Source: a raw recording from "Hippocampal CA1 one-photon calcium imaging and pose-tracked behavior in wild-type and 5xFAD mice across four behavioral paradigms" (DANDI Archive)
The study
The authors image dorsal CA1 in freely moving mice in open fields and a contextual fear task, to compare how cells represent place, movement, objects and context across days, genotypes and treatments (saline or the NMDA-receptor antagonist MK-801).

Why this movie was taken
It is one of 201 sessions, not chosen for what it shows. A male 5xFAD (Alzheimer's model) mouse, 11 months old, is re-exposed to a chamber explored 14 days earlier, where 7 days earlier it got a footshock then saline. No shock or injection today. Neurons express GCaMP6s (brighter when calcium rises), seen by head-mounted miniscope through a GRIN lens. Left: fluorescence, fixed contrast. Right: local dF/F above each pixel's 30th percentile, diffuse background subtracted (black 0, white +24.9%); field-wide changes show only on the left. 178 frames, each averaging 10 raw frames, about 0.34 s apart, 0-59.43 s, starting 75 s into the session; 2.5 µm per pixel; rigid motion correction; no bleaching correction. Scored freezing: 3.3-4.6, 7.1-9.6, 15.6-16.7, 17.7-19.0, 29.7-31.3, 31.9-36.6, 40.2-41.4, 42.6-43.9, 48.5-50.3, 50.7-52.9, 58.9-59.4 s. Motion index is highest in the 2-s bins starting at 12 and 22 s. The animal is not shown.

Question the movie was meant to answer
Which CA1 cells change in calcium, when, and is there any relation to movement or freezing?

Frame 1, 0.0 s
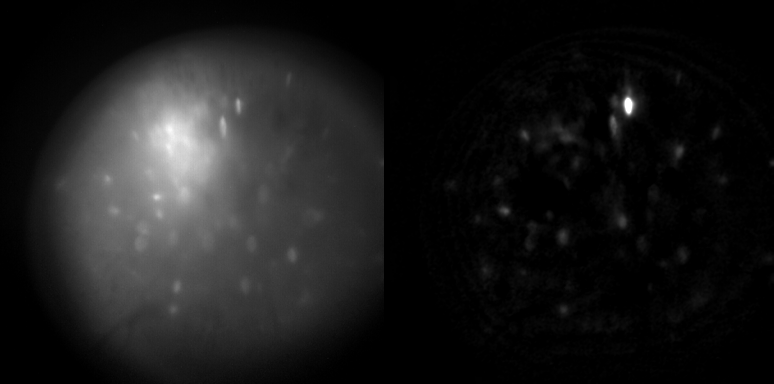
The CA1 network in this frame is sparsely active: one neuron is strongly elevated in calcium, a few others are weakly raised, and most of the field is quiet. CA1 pyramidal cells, the probable source of most of these signals, combine input from CA3 and entorhinal cortex. In other work they fire in bursts tied to place or context, so few are active at once. Spikes open voltage-gated calcium channels, and GCaMP6s reports the rise with a decay lasting a second or more, so a bright cell may have fired shortly before this frame.

The strongest cell saturates the dF/F scale, while its elongated neighbour is much weaker; their stretched shape may reflect proximal dendrite or lens aberration. Some compact cells are bright in raw fluorescence yet nearly dark in dF/F, so their brightness reflects high resting signal, not a current transient. The broad glow likewise probably comes from dense or out-of-focus expression, with only faint patches of change within it.

The recording asks whether such cells change with movement or freezing as an aged 5xFAD mouse re-encounters a shock-associated chamber. No freezing is scored now; the first bout starts at 3.3 s. Amyloid is unlabelled, and one frame cannot link activity to memory or disease.

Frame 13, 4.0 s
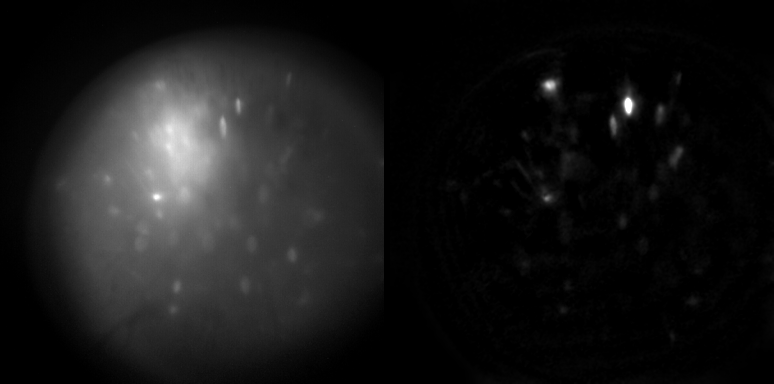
The active set of CA1 neurons is changing while its strongest member stays elevated. A neuron at the margin of the densely expressing region rises abruptly between 3.4 and 4.0 s, as expected if a spike burst opened voltage-gated calcium channels. Of two elongated neurons beyond the persistent pair, the nearer rises within about 0.7 s, and the farther, already raised, strengthens slightly. Several weakly active cells elsewhere fade, probably as calcium is cleared and GCaMP6s releases it.

The strongest cell stays saturated for the full 4 s, and its raw fluorescence barely changes, so repeated firing or lasting raised calcium is more likely than a single brief burst.

A compact cell below the dense region starts rising near 2.4 s, before freezing, and its raw brightness above its surroundings nearly doubles by 4.0 s; a baseline that includes its raised state makes the dF/F rise look small. Thin streaks converging on it brighten too, probably its dendrites. The signal summed over the cell also doubles and the field barely moves, so shift or refocusing is an unlikely cause.

Field-wide fluorescence falls about 8% around freezing onset at 3.3 s while the margin neuron rises, so the two need not share a cause.

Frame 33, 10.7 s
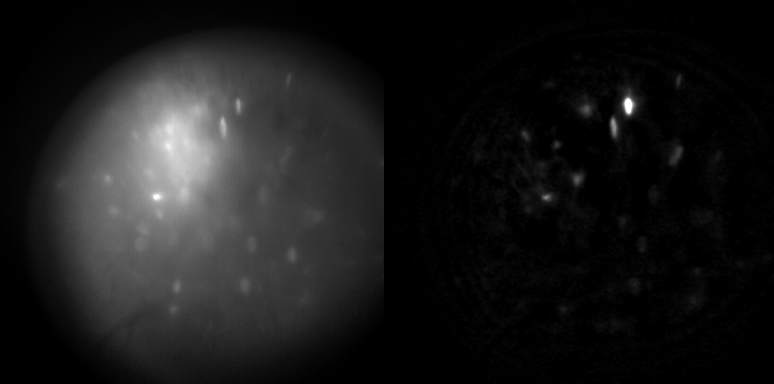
Over these seconds, CA1 activity passes between different cells while a few stay elevated. The neuron at the dense region's margin fades gradually and is nearly dark by 9.7 s. A fall lasting several seconds suggests tapering firing or slow calcium clearance on top of GCaMP6s decay. The elongated neuron closest to the persistent pair fades sooner, by 6.4 s, while the farther one stays raised.

A spot beside the compact cell, in line with its streaks, rises by 5.0 s, brightens again near 7.4 s and fades by 9.7 s. This favours a local calcium rise, in a second cell or a dendrite, over tissue shift. Within the dense region, a diffuse patch peaks near 6.4 s, probably out-of-focus cells or neuropil, and a row of small sources appears at 9.1-9.4 s, inside the second freezing bout (7.1-9.6 s), so cells here can become active during immobility. Two compact sources are then clear at 10.7 s: one near the pair, already visible at 8.4 s, and one beside the compact cell.

The saturated cell and its neighbour stay elevated through that bout and the moments around it, so neither tracks freezing here. Field-wide fluorescence hardly changes during the bout but climbs about 7% between 9.4 and 10.7 s.

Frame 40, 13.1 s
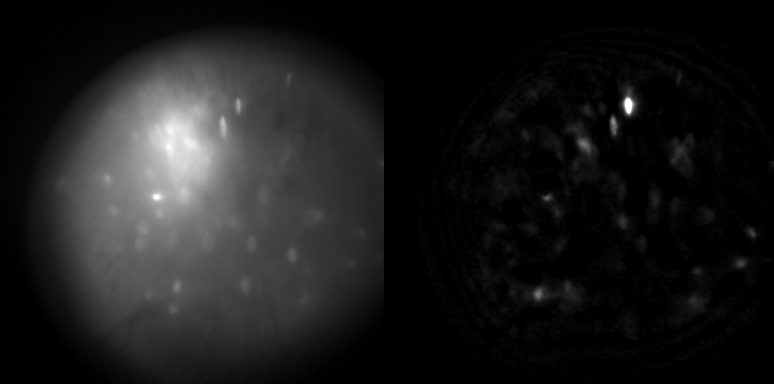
CA1 activity again passes to new cells, now as the animal moves most, with no freezing scored. The source near the persistent pair strengthens and spreads into a tapered shape at 11.1 s, then fades over two seconds; the one beside the compact cell is nearly gone by 12.1 s. A different source inside the dense region appears at 12.4 s and remains raised, while two small cells at the sparse edge climb gradually from about 11 s. A cell far below the dense region rises abruptly at 13.1 s, probably at the start of a burst.

An elongated source on the sparse side of the pair broadens into a crossed shape by 13.1 s, perhaps because an overlapping cell or process joins it. The pair keeps its place and shape, arguing against large tissue shift.

Raw fluorescence rises across the whole field by about 7% from 10.7 to 13.1 s, as movement increases. Shared drive to out-of-focus cells and neuropil could cause this, but so could blood-volume or optical changes. The saturated cell stays high during movement too. Sources that rise around 12-13 s could relate to locomotion or position, but this single episode cannot separate them.

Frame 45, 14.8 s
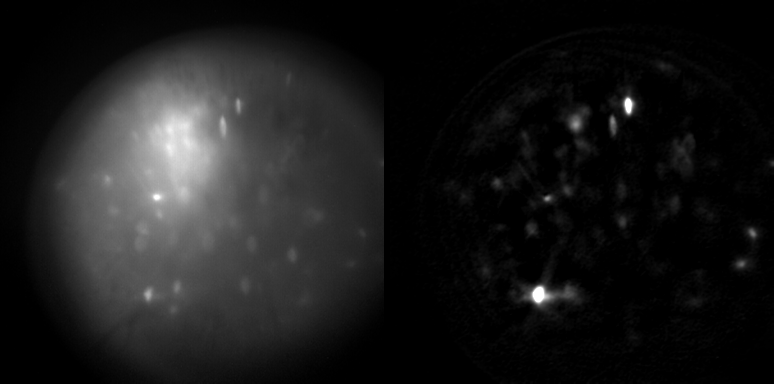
A neuron far below the dense region now enters its strongest calcium rise so far. The 13.1 s increase was only a first step: the cell holds that weak level through 13.8 s, then jumps to the dF/F ceiling by 14.1 s, and its raw fluorescence keeps climbing until 14.8 s. A small early event followed by a stronger spike burst would explain this. As it rises, a straight process more than 100 µm long appears from the soma toward the dense region, probably a dendrite invaded by back-propagating spikes. Its in-plane course could fit an oblique pyramidal cell or an interneuron with horizontal dendrites. A patch beside the soma was faintly active beforehand, so it may be a separate cell.

Within the dense region, activity passes from the 12.4 s source to a neighbour that appears at 13.4 s and peaks near 13.8-14.1 s. The two sparse-edge cells remain raised.

The first step falls inside the 12-14 s high-motion bin, and the main jump follows it by a fraction of a second, before freezing at 15.6 s. Movement could therefore have contributed, but one event cannot show it.

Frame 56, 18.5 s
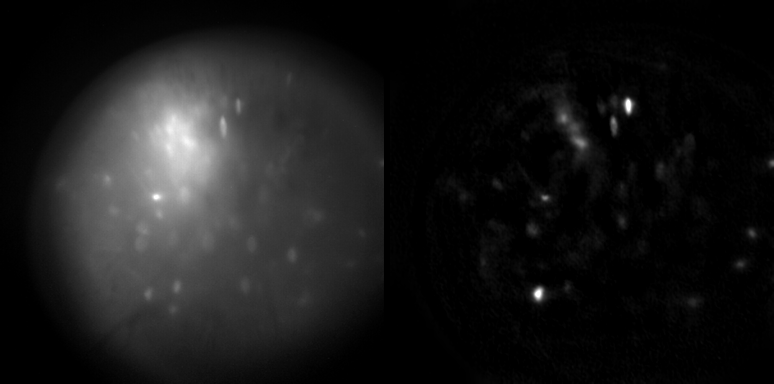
The neuron far below the dense region fires again while its calcium is recovering, as activity within the dense region moves between sources. Raw fluorescence in the soma falls after 14.8 s, steps up again at 16.5 s with a faint return of its long process, then declines; dF/F hides this second event because the core is saturated until about 18 s. The process is nearly invisible by 15.4 s. Thin dendrites clear calcium quickly because of their high surface-to-volume ratio, though their weaker signal also drops out of view first.

In the dense region, the cell that peaked at 13.8 s rises again at 16.1 s and then weakens. A second source, where one was active at 12.4 s, strengthens by 17.8 s, and a third on the opposite side by 18.5 s, forming an oblique chain of probably overlapping cells.

The rises at 16.1 and 16.5 s both fall within freezing (15.6-16.7 s), so immobility does not silence these cells, although field-wide fluorescence dips in each bout.

The persistent cell, steady until about 14 s, is now losing raw fluorescence despite its saturated dF/F. Its decline starts before this freezing.

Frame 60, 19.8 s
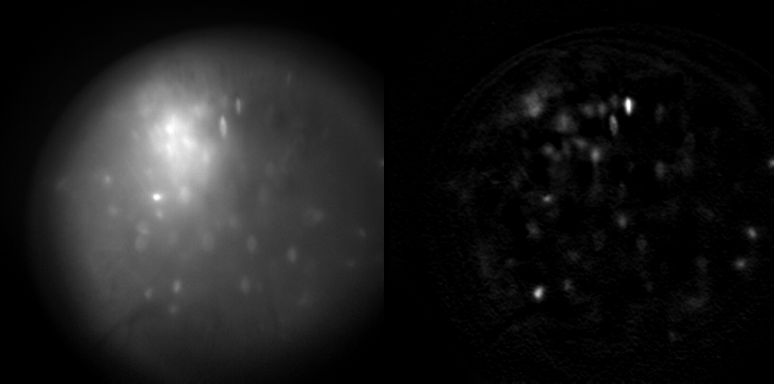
The calcium pattern in CA1's dense region reorganises just after freezing ends at 19.0 s. The oblique chain dims from 19.1 s. A compact source beyond its end emerges by 19.5 s and strengthens by 19.8 s, when several separate patches also appear, including a fast-rising one at the region's outer margin. The chain's parts do not fade in step, which favours overlapping cells over a single cell.

Raw fluorescence also brightens across the field, by about 7% from 18.8 to 19.8 s. Synchronous input to out-of-focus cells and neuropil as the animal leaves immobility could do this, as could a change in blood volume. Arcs at the lens rim and grainy texture appear in dF/F at the same time, so slight focus change or imperfect background subtraction may contribute, and the faintest patches should not be counted as firing cells.

The neuron far below keeps recovering, its bright core smaller and dimmer. The persistent cell has also begun to dim in dF/F, more slowly, while its neighbour and the sparse-edge cells stay raised across the freezing offset. The field-wide timing suggests a link to resumed movement, but one transition cannot establish it.

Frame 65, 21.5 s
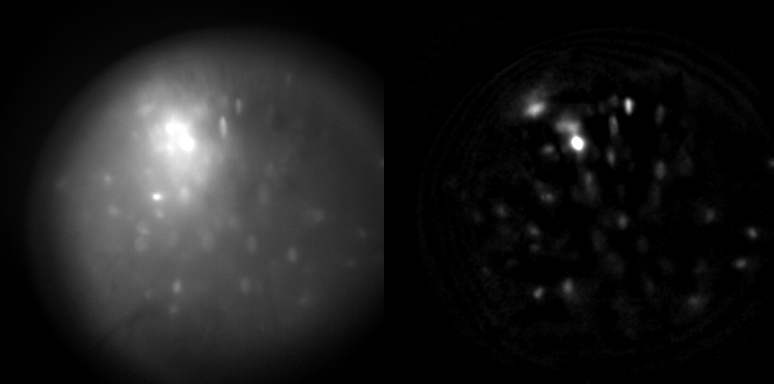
A neuron in CA1's dense region fires what is probably a strong spike burst about 1.5 s after freezing ended. It is at most faintly active at 20.1 s, near the dF/F ceiling at 20.5 s and broadly saturated from 20.8 s; raw fluorescence brightens at the same spot, so this is a real calcium rise. Staying saturated for a second fits slow GCaMP6s decay or continued firing.

An elongated patch trailing from the soma is diffuse at 20.5 s, clearest at 20.8 s and weaker by 21.5 s. It could be a dendrite clearing calcium faster than the soma, but its breadth and the gap between them also fit a second, out-of-focus cell.

The outer-margin patch condenses into a compact core by 20.5 s and persists, which supports a real local source there. Two small sources beyond the compact cell brighten at 20.5 s, then fade. The far-below neuron keeps recovering.

The burst precedes the high-motion bin starting at 22 s, so peak movement did not trigger it; movement onset remains possible.

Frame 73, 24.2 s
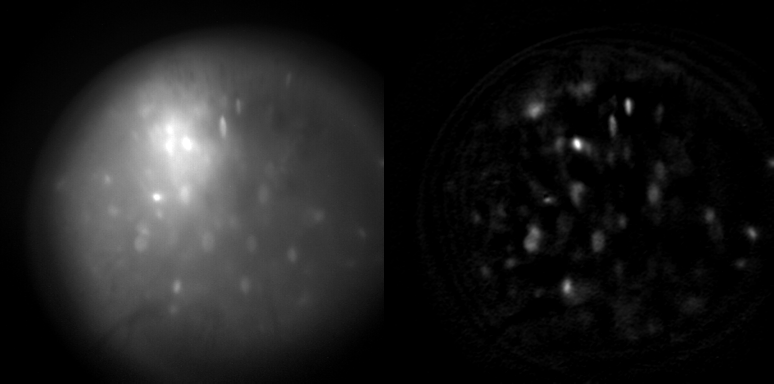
One CA1 neuron in the dense region is recovering from its spike burst as other cells become active during peak movement. Its saturated core shrinks steadily from 21.8 s, consistent with calcium clearance and slow GCaMP6s decay. The broad glow beside it resolves into a compact spot by 22.5 s and nearly vanishes by 23.8 s, favouring a neighbouring cell with its own time course.

At 21.8 s, a thin streak over 100 µm long links the burst neuron's vicinity to a newly bright compact source. The streak fades by 22.5 s while the source lasts beyond 23 s, as expected for a dendrite clearing calcium faster than its soma, although which cell owns it is unclear. Another source at the dense region's outer border peaks around 22.5 s, then blurs.

Field-wide fluorescence reaches its highest level so far at 22.8-24.2 s, in the 22-24 s peak-motion bin. By 24.2 s, several cells with high resting fluorescence brighten in raw signal as well, and a neighbour of the burst neuron begins to rise. Sideways displacement stays far below a cell width, but focus change is not excluded, and the shared field-wide rise could lift these cells together; they remain weak evidence for cell-specific movement coding.

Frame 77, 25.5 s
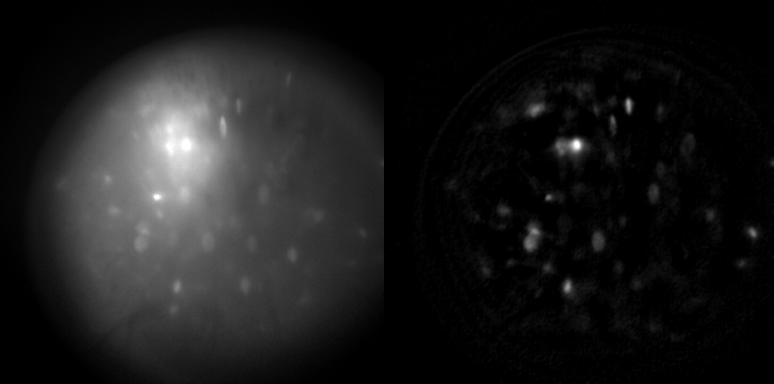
A neuron in CA1's dense region probably fires again before its earlier calcium load has cleared. The core left by the 20.5 s burst is compact through 24.8 s, then abruptly brightens and broadens at 25.2 s in both dF/F and raw fluorescence. A new burst adding to residual calcium would explain this, although its rounder outline could include an overlapping cell. A neighbour on the side away from the sparse region strengthens earlier, from 24.5 s, so scattered light from the main cell does not fully explain it. Farther into the region, a tapered patch fades steadily and is nearly gone by 25.5 s.

The compact cell's dark edge is gone by 24.5 s, as expected if a brief shift had reversed. Several cells with high resting fluorescence stay raised afterwards, so that shift alone does not explain their signal; a slower focus change remains possible.

The renewed rise follows the 22-24 s peak-motion bin, without freezing, so neither state clearly accounts for it.

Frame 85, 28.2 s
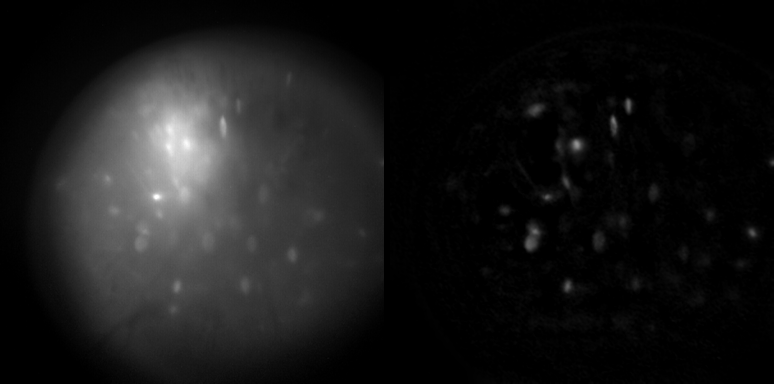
A neuron in CA1's dense region is clearing the calcium from its renewed burst. Its core is still saturated at 25.9 s, then dims and contracts steadily through 28.2 s with no new jump, a decline lasting seconds that fits calcium removal plus slow GCaMP6s decay. Its neighbour fades to a thin remnant by 27.9 s while the main cell is still bright, supporting a separate source rather than scattered light alone.

At 27.9 s a tapered process appears between this area and the compact cell, and it is visible in raw fluorescence too. A fine streak reappears on the compact cell's other side, and the cell itself brightens. Dendrites carrying calcium could explain this, but an elongated neuron toward the sparse side, bright at rest, strengthens simultaneously. Such joint change in separate structures also fits a small focus shift.

Several faint oval cells weaken meanwhile. No freezing is scored here; the next bout starts at 29.7 s, so none of these changes is a response to immobility.

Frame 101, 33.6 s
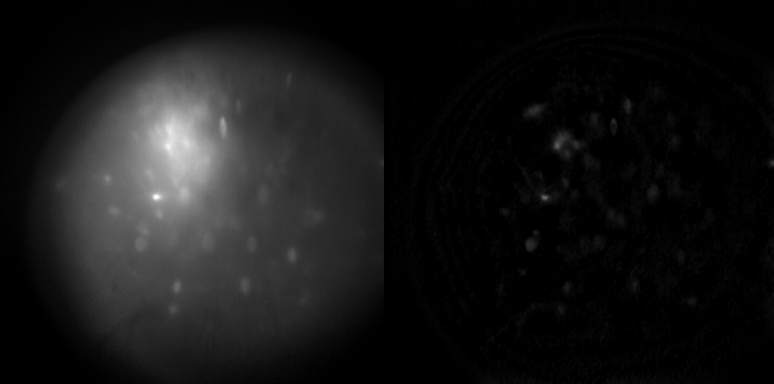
Activity in CA1's dense region passes from the recovering burst neuron to its close neighbour, the one already raised at 24.5-25.2 s, while much of the network quiets. The neighbour strengthens slightly by 29.2 s, jumps at 29.9 s and peaks near 30.2 s in raw fluorescence and dF/F, then weakens beyond 31.9 s, which fits a new burst followed by slow decay. Its small first rise precedes freezing at 29.7 s, but its main jump comes within the first frame of immobility, so this cell can fire as the animal freezes. A small source beside the compact cell also emerges by 30.9 s, while the tapered process seen at 27.9 s is gone.

Field-wide fluorescence follows the behaviour: it falls about 8% in the first bout (29.7-31.3 s), partly recovers in the brief gap, then falls again after 31.9 s. Many oval cells dim, partly recover and fade on the same schedule, and the elongated sparse-side neurons are weak by 33.6 s. Reduced shared drive during freezing could explain this. Joint change across separate cells also fits focus shift or a blood-volume change, especially as vessel-like lines appear in dF/F at 33.6 s.

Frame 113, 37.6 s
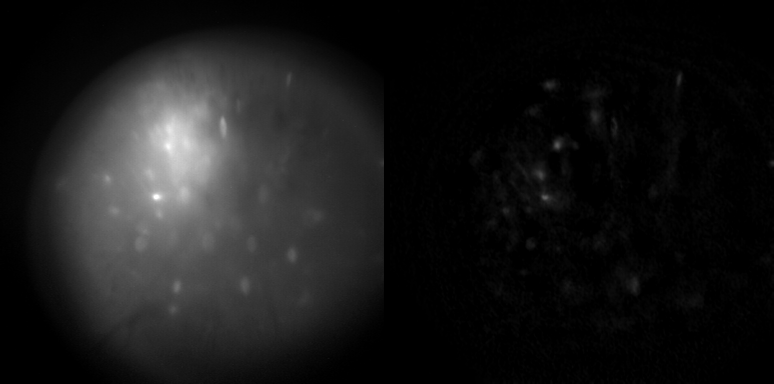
CA1's field-wide fluorescence sinks through this long freezing bout and recovers as it ends: it reaches its lowest level yet at 36.3 s, then climbs about 16% by 37.6 s, after freezing stops at 36.6 s. The dense-region neighbour, active from 29.2 s, fades to a faint remnant by 36.3 s, consistent with calcium clearance and slow GCaMP6s decay; an oval cell beyond the compact cell dims sooner, by 34.9 s. No source nears the dF/F ceiling, and the early saturated cell has almost lost its signal.

At 36.6 s the margin neuron that fired at 4.0 s rises again, right at the freezing offset, and an elongated neuron far into the sparse side strengthens by 36.9 s. By 37.6 s the dense-region neighbour itself begins another rise, and a source beside the compact cell brightens.

This resembles the change after freezing ended at 19.0 s, strengthening the case for a movement-linked signal. Renewed drive to out-of-focus cells and neuropil would produce it. The rim arcs and vessel-like lines disappear simultaneously, however, so a focus or blood-volume change could contribute, most of all to the faint patches.

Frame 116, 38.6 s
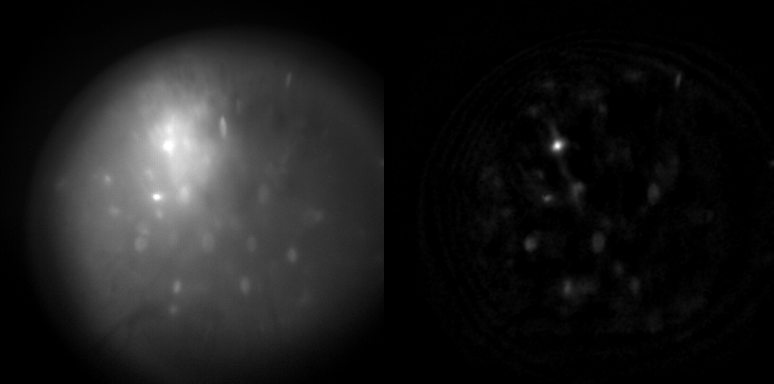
A neuron in CA1's dense region fires what is probably its strongest burst so far about 1.5 s after freezing ended. It occupies the position of the neighbour that was active at 24.5 and 29.9 s, so one cell probably fires repeatedly. Its soma, weakly raised at 37.6 s, climbs steeply through 37.9 s and nears the dF/F ceiling by 38.3 s, with raw fluorescence rising around the same spot. A process leaves the soma toward the outer margin, faint at 37.9 s and clear by 38.3 s. Another on the opposite side is clear by 38.6 s and runs over 100 µm to a broader source. Back-propagating spikes loading dendrites with calcium would explain both, though that source overlaps a cell bright at rest and may be separate.

The patch between this neuron and the compact cell fades meanwhile. Several resting-bright oval cells strengthen together, more slowly, as field-wide fluorescence keeps climbing, so shared drive, background or focus may explain them.

The delay resembles the burst after the 19.0 s freezing offset, but this cell also jumped as freezing began at 29.9 s, so it is not simply a movement-onset cell.

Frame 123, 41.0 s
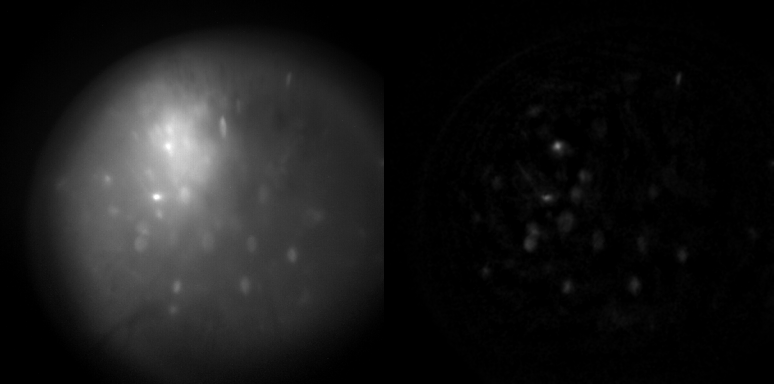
The neuron that burst after freezing ended is clearing its calcium, dendrites first. Both processes leaving its soma are still visible at 38.9 s, faint by 39.3 s and gone by 39.6 s, while the soma only dims and contracts gradually through 41.0 s. Fast clearance from thin dendrites would explain this, although weak signals also drop out of view sooner. The broader source at the end of the longer process outlasts it beyond 40 s, favouring a separate cell. A patch beside the soma, on its sparse side, emerges by 38.9 s and fades by 41.0 s, so it is probably a neighbour.

Activity also shifts among the oval cells: one between the compact cell and the far field strengthens by 40.3-40.6 s, while an elongated sparse-side neuron weakens. These opposite changes are hard to explain by uniform dimming, but uneven focus change remains possible.

Freezing begins at 40.2 s, after the soma's decline started, so immobility did not trigger that recovery. Field-wide fluorescence, high until then, drops about 7% by 41.0 s, repeating the fall seen in earlier bouts.

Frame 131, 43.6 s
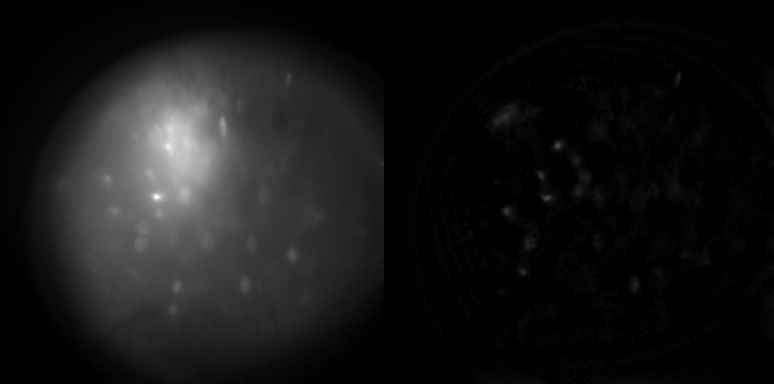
Activity within CA1's dense region passes between neighbouring cells, then shifts to small sources outside it while the animal freezes again. Around the end of freezing at 41.4 s, a source on the region's sparse side brightens (41.3 s). It is matched by an adjoining source at 42.0 s, which outlasts it to 42.3 s before both fade. This staggered order suggests two overlapping cells firing in turn, though both changes are modest in raw fluorescence. The earlier burst neuron keeps clearing calcium without a new jump.

During freezing from 42.6 s, field-wide fluorescence falls about 7%, yet a small source on the far side of the compact cell strengthens, and others beside and below it are clear by 43.3 s. A diffuse patch at the outer margin appears then and grows by 43.6 s, probably out-of-focus cells or neuropil. Its rise within freezing weakens the earlier idea that such margin activity follows resumed movement, and shows that local sources can oppose the field-wide trend. Oval cells fade, the compact cell starts to dim and its fine streaks vanish; focus shift may explain part of this switch.

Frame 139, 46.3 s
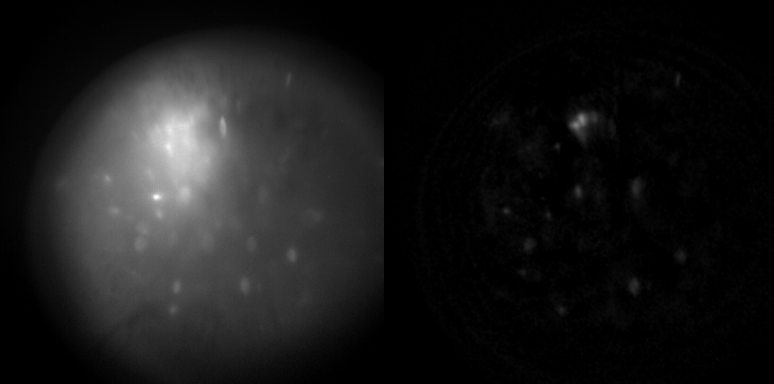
Two closely packed neurons on the sparse-facing side of CA1's dense region probably fire in succession soon after freezing ends at 43.9 s. One is inactive at 44.0 s, visible at 44.3 s and bright by 44.7 s, with a faint tapered glow on either side of its soma that could be calcium in proximal dendrites or scattered light. An adjoining core, at the site active at 13.8 and 16.1 s, appears by 45.0 s and nearly matches it by 45.3 s. Both then dim slowly, as GCaMP6s decay predicts. A wedge and a patch beside them are clear by 46.0 s, probably further out-of-focus cells or processes.

Field-wide fluorescence stays low until 45.0 s and only then climbs about 10% by 46.3 s, so the pair's firing does not simply ride on it. The outer-margin patch fades after freezing ends, opposite to a movement-onset response. The compact cell, raised since about 4 s, loses its dF/F by 45.7 s as its raw signal falls slowly, probably calcium recovery at last. Focus shift could contribute to these later changes, but hardly to the pair's staggered onset. The pair rises sooner than the two earlier post-freezing bursts, so no fixed delay emerges.

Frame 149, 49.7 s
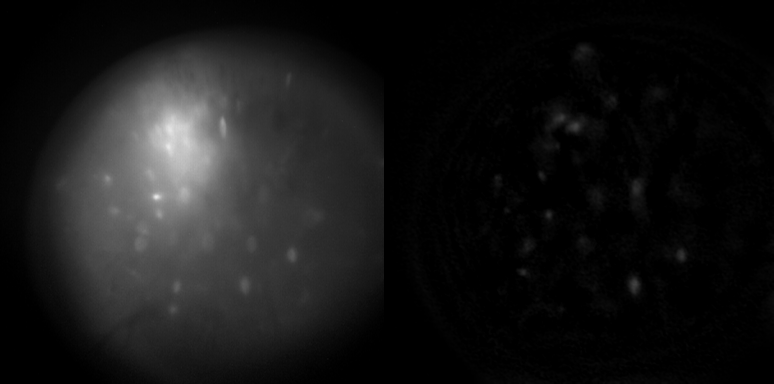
Activity in CA1's dense region passes to a neighbouring source, then partly returns as freezing begins at 48.5 s. The two closely packed neurons keep losing calcium through 48.0 s. Meanwhile a compact core with a diffuse glow, on their outer-margin side, appears by 46.7 s, stays near its peak from 47.3 to 48.3 s and is faint by 49.7 s. The glow is probably an out-of-focus part of that cell or a neighbour.

A source at the packed neurons' site starts brightening again by 48.3 s and peaks near 49.0 s, during freezing, probably from renewed firing or an overlapping cell. Another core joins beside it by 49.7 s, so these cells can rise during immobility as well as after it, even though field-wide fluorescence falls about 7% from 48.3 to 49.7 s.

A patch near the lens rim, faint at 47.0 s, is strongest at 49.0 s, when a streak extends from it toward a small source; calcium in out-of-focus cells or processes is likely. The compact cell keeps losing signal. The elongated sparse-side source and far oval cells stay raised throughout, so they do not track this freezing onset.

